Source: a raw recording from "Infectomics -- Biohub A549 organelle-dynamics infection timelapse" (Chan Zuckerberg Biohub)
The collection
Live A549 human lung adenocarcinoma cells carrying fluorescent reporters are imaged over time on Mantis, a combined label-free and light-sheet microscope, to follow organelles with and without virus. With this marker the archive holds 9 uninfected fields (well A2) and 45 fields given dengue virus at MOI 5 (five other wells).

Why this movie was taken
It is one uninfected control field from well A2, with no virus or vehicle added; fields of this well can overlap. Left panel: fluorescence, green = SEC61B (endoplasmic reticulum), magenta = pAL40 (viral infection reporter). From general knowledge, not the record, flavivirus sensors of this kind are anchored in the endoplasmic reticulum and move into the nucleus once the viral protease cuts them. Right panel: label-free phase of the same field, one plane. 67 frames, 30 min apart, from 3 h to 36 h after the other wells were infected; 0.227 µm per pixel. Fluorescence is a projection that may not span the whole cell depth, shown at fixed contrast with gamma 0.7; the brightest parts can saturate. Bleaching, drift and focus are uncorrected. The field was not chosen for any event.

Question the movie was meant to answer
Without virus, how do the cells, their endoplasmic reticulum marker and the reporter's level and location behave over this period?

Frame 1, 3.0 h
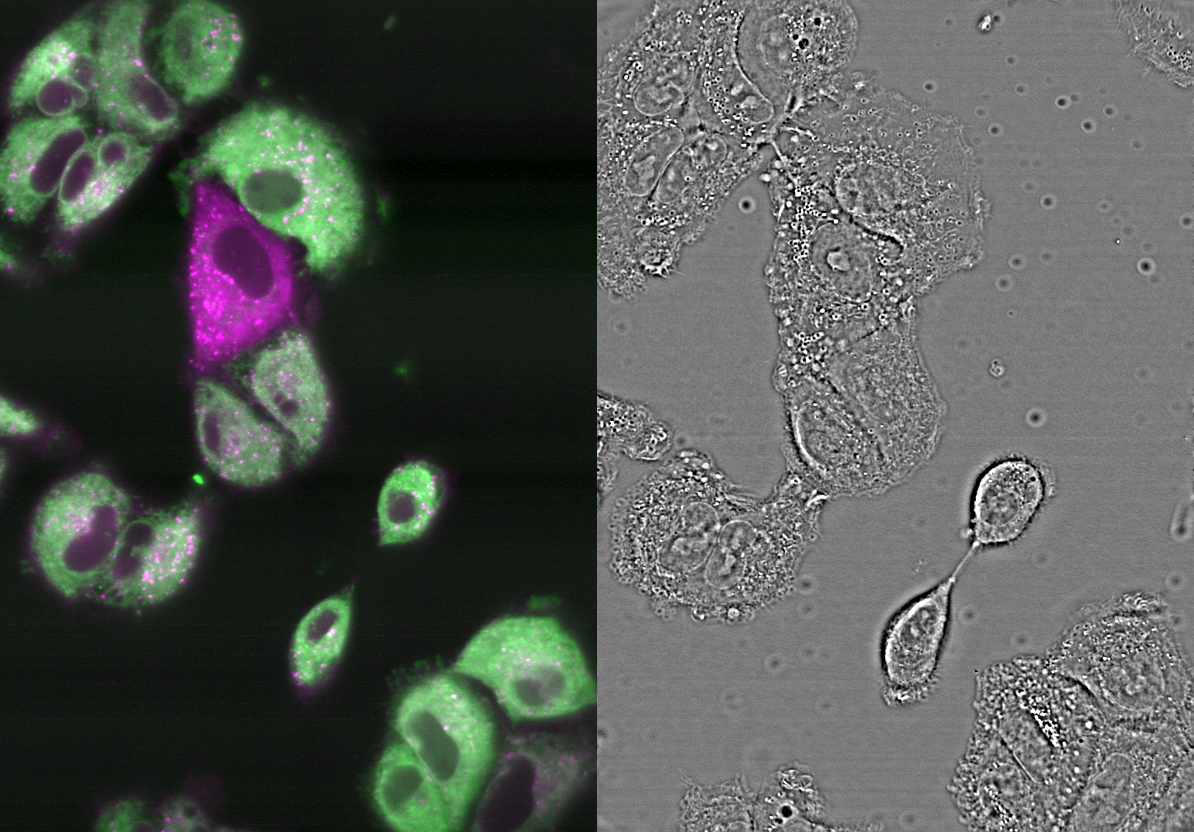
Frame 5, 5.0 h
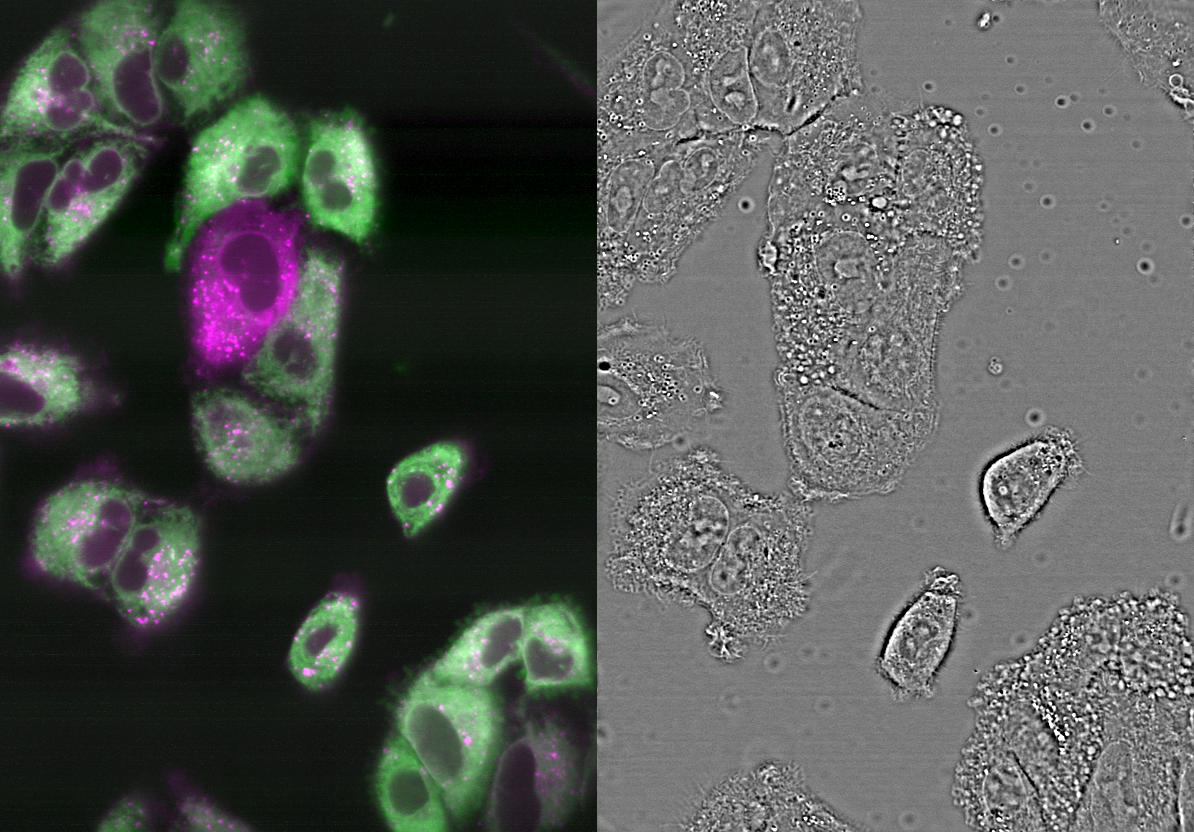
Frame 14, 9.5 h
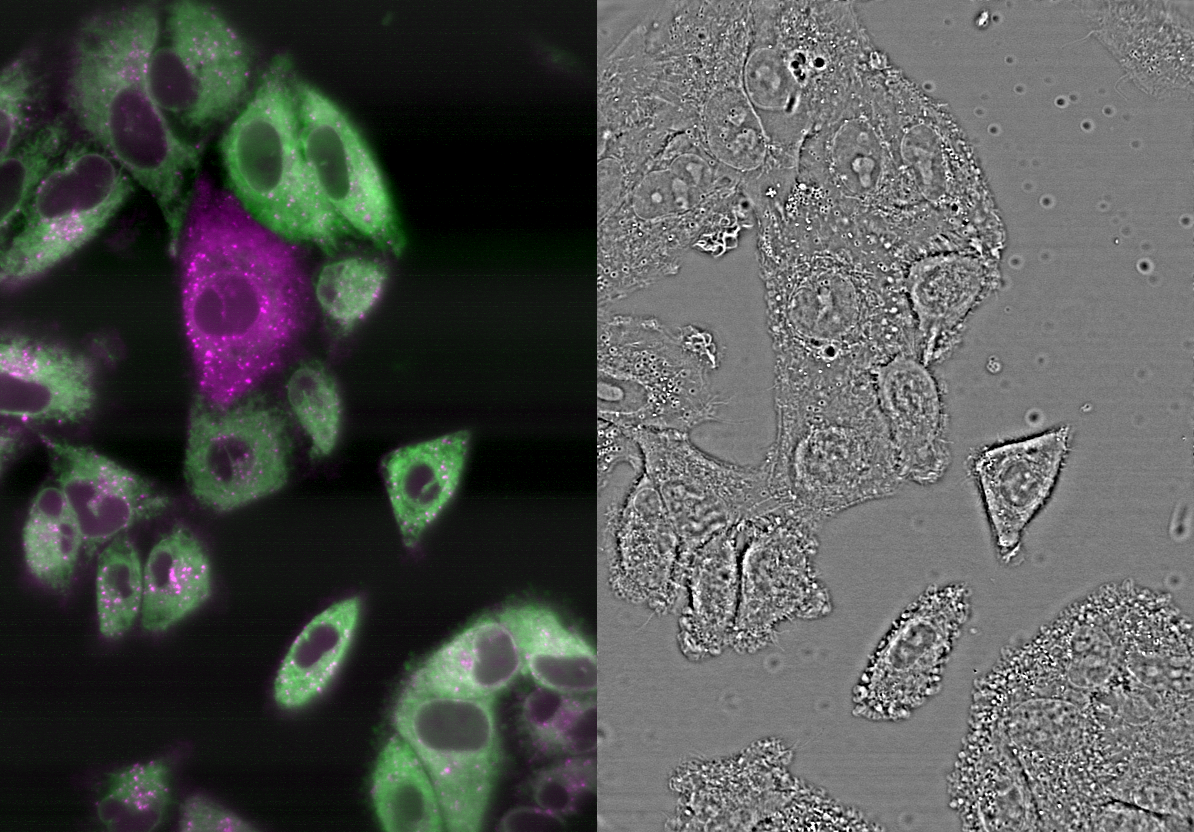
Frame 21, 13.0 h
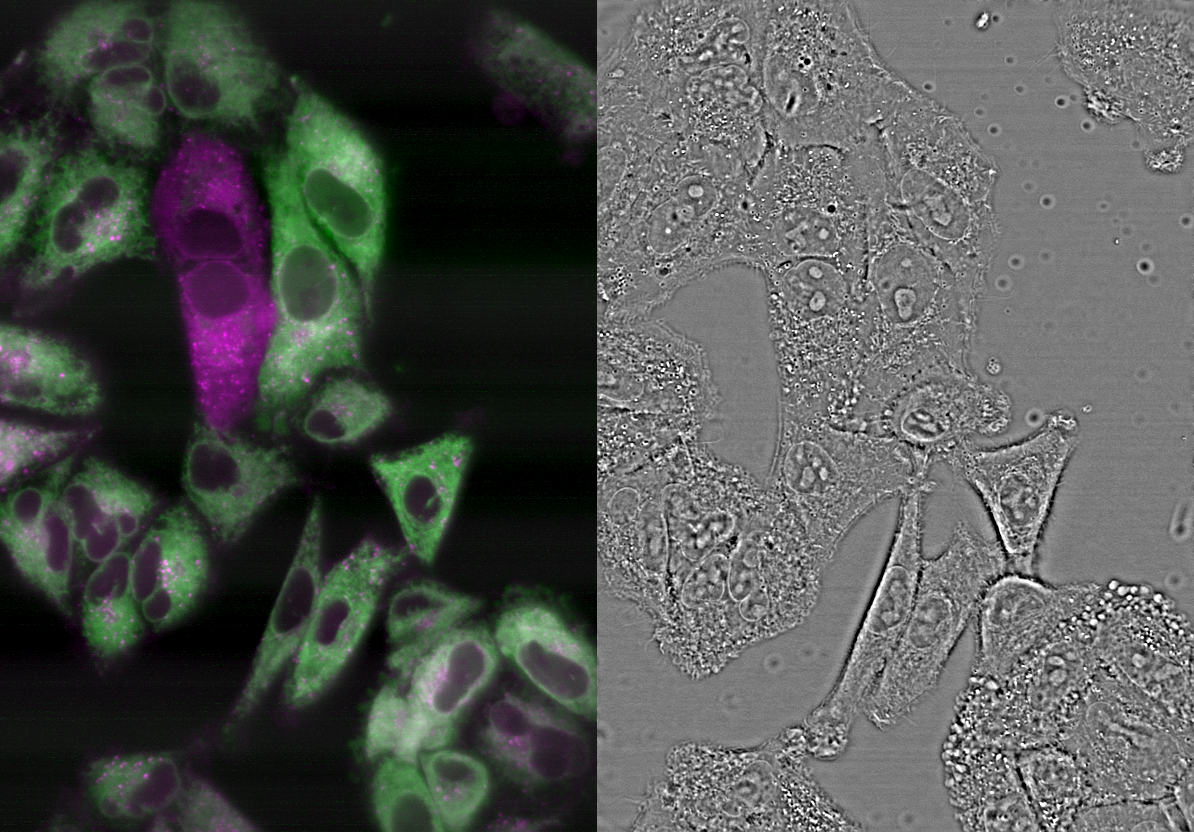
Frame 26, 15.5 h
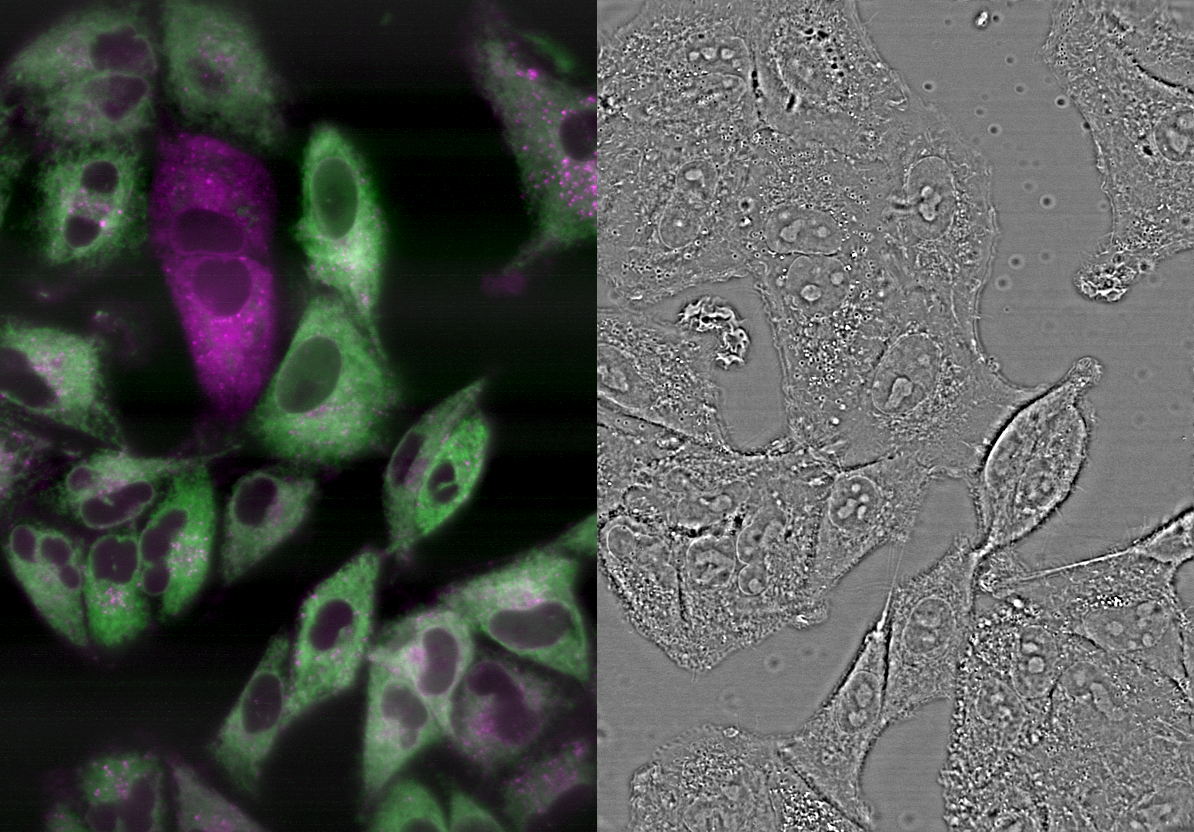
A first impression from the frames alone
Nuclear SEC61B haze differs between two similarly bright lineages and persists through division. Seen: the upper bright family has pale, SEC61B-filled nuclei at 3, 10.5, 19 and 26 h. The tethered-pair cell has comparably bright cytoplasm but nearly black nuclei, and at 25.5-26.5 h the two types touch in the same focal area. The haze returns in daughters after mitosis. The chromosome zone also looks partly filled in the pale family (3.5, 19.5 h) but black in the other (27.5 h). Overlying ER should not sort so cleanly by lineage. Inference: the pale family may carry a soluble, clipped or mistargeted tag, or be consistently thicker over the nucleus. Either would affect how well SEC61B serves as a membrane mask.

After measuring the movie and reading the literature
One cell family keeps green signal in nuclei
In one family of uninfected lung cells, a green marker meant only for the endoplasmic reticulum also fills the nucleus through three divisions, while two equally bright neighbouring cells have nearly black nuclei; dimmer spots at the nucleoli suggest the signal is really inside the nucleus, but its cause is untested.

Two limits come first. Whether the signal lies inside the nucleus needs single optical planes, and its cause needs photobleaching or a blot; none is available. The lineage comparison is one pale family against one dark pair.

SEC61B is anchored in the endoplasmic reticulum, so nuclei should look dark. In one bright family they are filled with a grey-green haze; in the two tethered cells they are nearly black. The nuclear-to-perinuclear ratio is 0.34-0.51 in two pale sisters and 0.06-0.20 in the dark pair, without overlap, and the gap stays at matched brightness. In 6 of 6 frames with both types side by side the ratios are 0.35-0.46 and 0.11-0.13, so frame-wide focus, bleaching and display are not the cause. After 3 of 3 divisions in the pale family the daughters are pale again.

The projection could add reticulum above and below the nucleus, and elsewhere it probably does. The best available test is the nucleolus: in the pale family green falls where phase shows nucleoli (correlation about -0.46), which overlay should not do. The dark pair shows little dip, but its weak signal makes that a poor test. Red in the same pale nuclei shows almost none.

Several results count against a simple account. Red nuclear ratios are about 0.45 in both families, even where green is 0.12, so red is a weak control for thickness. A dividing cell at the lower dark cell's position gave 0.43 for the chromosome zone, against 0.08 in the upper dark cell and 0.22-0.30 in the pale family, so I drop the mitotic claim. A rotation control failed in the young pale daughters. A dark-family daughter climbed to 0.26 late. In main, 19 of 58 bright pale nucleus-frames lack a clear dip.

Elsewhere, pale nuclei with dips appear in 3 of 5 movies: 27/34, 66/78 and 5/9 pale nucleus-frames, against 2/39, 3/36 and 2/61 dark ones; A_2_000002 is unclear (8/41 vs 0/5) and A_4_000002 lacks them (0/2). Inheritance was not followed there, and two of the three share this well.

A nucleoplasmic pool in the pale family is likely (0.83). Free or clipped tag is the simplest inferred cause (0.62). Unanchored full-length protein remains possible: pale cells are brighter in A_2_002000 though dimmer in B_3_002001, and BAG6 can carry a tail-anchored protein to the nucleus in yeast (PMC3606182). The record names no construct or clones. The practical point is modest: nuclear green in this line should be checked before SEC61B is used as a membrane mask.

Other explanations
1. Overlying or out-of-focus ER gathered by the projection, or a thicker cell: about 0.12 as the main cause in A. For: the projection and its depth are unknown; B nuclear green also rises with cytoplasm (slope 0.19); most pale nuclei in A_2_000002 lack a dip; late ratios rise with crowding. Against: the ratio differs between neighbours at matched brightness, and overlay should not copy nucleoli. Light loss at a nucleolus could dim overlay, but should dim red too; red fell 0.003 where a 25% fall would be about 0.017.
2. Full-length SEC61B not inserted in membrane: about 0.17. Precedent: BAG6 binds Sec61beta in vitro and carries another tail-anchored protein, GFP-Sed5, to the nucleus in yeast lacking Get5 (PMC3606182). Expression overload is favoured by A_2_002000, where pale nuclei are in brighter cells (0.44 vs 0.24); opposed by B_3_002001, where they are in dimmer ones (0.32 vs 0.65), and by matched brightness in main.
3. SEC61B on the inner nuclear membrane: 0.04; should give rim and folds.
4. Bleed-through or autofluorescence: 0.05; the strong-reporter cell is nearly dark in green.
5. Stray cells of another tagged line or a second green transgene: not excluded, counted within soluble tag.
6. Gamma or saturation: excluded as the cause, since both families share frames and gamma was undone.

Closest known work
Nearest opened: PMC3606182 (passages): BAG6 binds Sec61beta in vitro and moves GFP-Sed5 into the nucleus in yeast lacking Get5. Same: a tagged tail-anchored protein can be nuclear. Differs: forced, in yeast, and the relocated protein is not Sec61beta. Left as new: an untreated-cell family difference in nuclear SEC61B-channel signal, kept through divisions, in this reporter line.
PMC6053083 (passages): GFP gradient between nucleoplasm and nucleolus in HeLa. Same: signature expected of soluble tag. Differs: free GFP by design.
PMC9640912 (passages): FlavER, nuclear reporter after dengue protease cleavage, not in mock U2OS. Same: ER-anchored tag released to the nucleus. Differs: protease driven; no family-specific leak of the marker in the passages read.
Not opened, abstract openings only: PMC9395592 (red-protein short isoform gives background), PMC3931630 (mCherry released from a fusion), PMC4582399 (Sec61beta mRNA). Searches cover open PMC titles and abstracts only.

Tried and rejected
Nearest-neighbour tracks merged the A sisters; anchored tracks replaced them, leaving 6 frames for one sister and at least one bad outline (303 square micrometres). The A f43 mitosis window of a check (0.09) lay off the chromosomes; re-placed it gave 0.22. The B f53 value of 0.43 was not re-placed and cannot now be, so the mitotic comparison is dropped as evidence. The f54 window (0.01 minimum, 0.28 at the 5th percentile) is unreliable. Cytoplasm texture (0.083 A, 0.095 B) overlaps. Field-overlap test failed on a fixed phase pattern. The pale fraction in B_3_002001 rose 0.49 to 0.72 with time; not pursued, and virus or focus could contribute.

